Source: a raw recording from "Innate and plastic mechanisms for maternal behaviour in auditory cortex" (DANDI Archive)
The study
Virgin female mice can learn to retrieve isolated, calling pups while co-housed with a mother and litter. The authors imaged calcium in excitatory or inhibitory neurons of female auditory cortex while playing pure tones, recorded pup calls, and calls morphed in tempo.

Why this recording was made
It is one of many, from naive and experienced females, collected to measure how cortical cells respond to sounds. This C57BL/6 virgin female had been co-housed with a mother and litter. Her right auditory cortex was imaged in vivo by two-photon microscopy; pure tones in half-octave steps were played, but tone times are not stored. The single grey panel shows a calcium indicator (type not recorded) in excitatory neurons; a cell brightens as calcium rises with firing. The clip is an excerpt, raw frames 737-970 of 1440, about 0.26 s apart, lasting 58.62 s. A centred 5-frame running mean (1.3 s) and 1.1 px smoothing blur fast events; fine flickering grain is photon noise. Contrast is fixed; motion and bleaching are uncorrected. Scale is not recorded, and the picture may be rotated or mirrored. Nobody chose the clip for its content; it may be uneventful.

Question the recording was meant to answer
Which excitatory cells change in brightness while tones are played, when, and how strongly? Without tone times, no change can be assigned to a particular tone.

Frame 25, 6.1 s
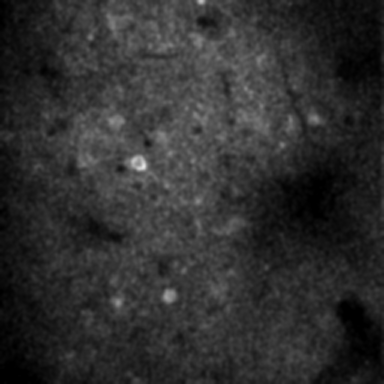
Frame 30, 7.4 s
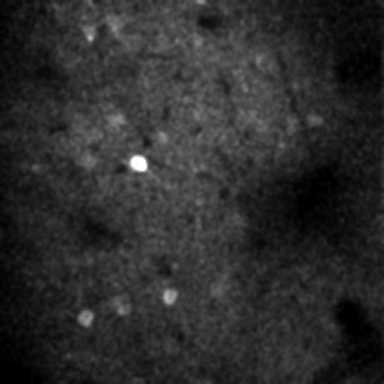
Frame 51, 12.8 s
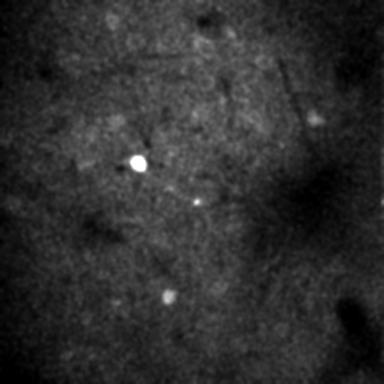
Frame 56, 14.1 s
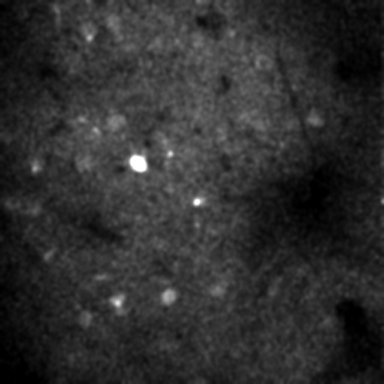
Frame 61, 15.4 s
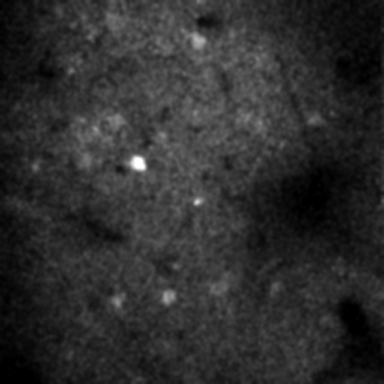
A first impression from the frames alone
Much of the same set of cells and processes appears to reassemble each time the neuropil swells (about 6.5, 13.5 and 34.5 s). Seen: the lower-left ring and the soma beside it brighten near 6.7, 14.1 (weakly) and 34.3 s. These are the three times the notes record a neuropil rise of 5-7%. The contact sheets add what looks like a short horizontal segment in the same place at 13.3-14.1 and 34.3 s, and a left-margin process or bead in the same place at about 14.1 and 34.3 s. The lower bead under the distal spot also returns at about 6.7, 13.6 and 35.1 s. The match is partial: the upper-left wedge joins the first two events, while a different upper-left spot lights at 34.3 s. Inference: this could be a repeating cortical ensemble, driven by a repeated tone or by a spontaneous packet of activity, rather than independent small groups. The strongest rival is that the tissue returned to the same depth, which would re-expose the same faint structures and also lift the neuropil.

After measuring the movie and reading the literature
Part of a cell group fires together thrice
In a mouse's hearing cortex, two structures out of five clearly lit up in all three of the largest brightenings of the surrounding tissue within one minute, and the other three joined some of them, but none of the five smaller brightenings brought the group back.

What could not be tested comes first: there are no tone times, no z-stack and only 234 of 1440 raw frames, so the cause of these events is open.

The first reader saw the same faint structures light together at three rises of the tissue background. Counted strictly, three of five named members fire at 6.8 s, four at 13.8 s and five at 34.6 s. Only the lower-left ring and the small bead clear the threshold in all three, the ring weakly at the second. The horizontal segment and left process are plain at 14 and 34 s and absent at 6.5 s.

The coincidence is more than chance. Among 33 possible triplets of neuropil peaks, the named one has the most similar active spots, p = 0.011 after allowing for the choice. But the first and second events share four spots, the first and third three, and the second and third only one, which is chance. Five other neuropil peaks do not bring the group back; at most the soma fires, at 47.4 s. Over all eight, similarity is not above shifted times (p = 0.21). Outside the three events the five members are uncorrelated (0.04). So 'each time the neuropil swells' fails: it is three of eight.

The signals look like calcium. The ring fills over about a second, a fine process appears above it, and its neighbour barely changes. Dark-marker contrast is unremarkable at the events, and a control shows it would reveal strong but not slight defocus; the marker fingerprint is too insensitive to help. Two results lean the other way: fingerprints of the last two events agree slightly (0.15), and background components absorb much of the third neuropil peak. A gain change is unlikely because the rise is patchy.

Running-mean filtering broadens events and hides order within about 1.3 s, but shifts and five-frame subsampling keep the result.

My reading is that overlapping but changing cells and neurites take part in shared local rises. Whether tones drove them is undecided. The segment and process may belong to one cell, though no continuous line joins them in the 14 s frames. Of two other recordings of this mouse, in a different field, one shows some comparable group. Recurring ensembles matching between spontaneous and evoked activity are known in auditory cortex, with changing members in visual cortex. The source paper could not be read. The finding is partly real, and ordinary.

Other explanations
1. Return to one depth, about 10%. Against: lateral shifts are at most about 1 px and not event-locked; dark-marker contrast is +0.68, -0.48, -0.38 SD at the events; ring and neighbour behave differently. Positive control: blurring structure at the events by 1 px moves contrast by about 1 SD and by 1.5 px by 1.5-1.9 SD, so a strong defocus would show, a slight one would not. The marker fingerprint is insensitive (0.04 / 0.01 / 0.15 becomes only 0.13 / 0.08 / 0.22 at 1.5 px), so its null result counts little. For this rival: the 0.15 between the last two events is 1.8 SD above typical, and four background components explain 31% of neuropil variance, taking the third event from 2.33 to 0.87 SD; these may carry neuropil activity itself.

2. Independent cells plus selection of times and members, about 15%. Corrected tests give p = 0.011 and 0.035, not overwhelming with three events.

3. A repeated tone: undecidable, perhaps 25% within the best explanation. Intervals are 7 and 21 s, but the onset period of 6.93 s scores 2.36, below the null 95% of 2.90.

4. Segment and process are one neurite, about 35%. They share r 0.83 and both light near 58 s, but the line between them is dark at 14 s and only partly lit at 33.9 and 58 s, and r is 0.43 outside 14 and 34 s, 0.27 if 58 s is also left out. Not a continuous in-plane process at 14 s; an out-of-plane link remains possible.

5. Brightness or gain change, under 3%: the large vessel changes by -2.5 to +3.4 units while the centre rises 15-23.

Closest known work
Nearest: PMC6017807 (passages opened): in anaesthetised rat auditory cortex, synchronous groups are stable through a recording, and about 72% of spontaneous and evoked ensembles match. Same idea; differs in species, electrodes, time scale and far larger data. Left as new here: only that neurite-sized structures join, in three events, which is not a finding by itself.

PMC8376248 (passages opened): two-photon ensembles in mouse visual cortex, partly stable, membership changing. Same method and kind, other area.

PMC4697675 (opened in full): abstract saying local activity in mouse auditory cortex falls into few states, citing Bathellier 2012 (not opened).

PMC11097631 (passages opened): sound-evoked ensemble correlations in mouse auditory cortex with known sounds.

PMC5519560 (passages opened): spatially coherent neuropil shared with mean cell activity in mouse V1.

PMC10372447 (abstract passage only): clustered layer 5 activity in auditory cortex.

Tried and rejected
- Registration as the cause: shifts at most about 1 px, not event-locked.
- Depth return: contrast and background similarity do not mark the events, with limited sensitivity.
- Averaging: the 5-frame mean and 1.1 px smoothing stretch events and could merge firing within about 1.3 s, so order and true synchrony are untested. They do not create the coincidence: ring and bead stay above half peak for 8-9 frames, mean r from every fifth frame is 0.43-0.51, and circular shifts keep the same smoothing.
- Excerpting: 234 of 1440 raw frames hold only three events; whether the group returns elsewhere is unknown.
- Periodicity: 6.93 s (main) and 4.01 s (rec_15980488) below the null; 8.59 s in rec_15980486 barely above its 95% level.
- First overlap test (9 against 0.8 by chance) set aside: its null also removes activity at the event times. Size-matched test used instead.
- Stability across the two other EV122 movies, which share a field: r = 0.068, above permutation (95th percentile 0.025) but tiny and possibly inflated by repeated spots.

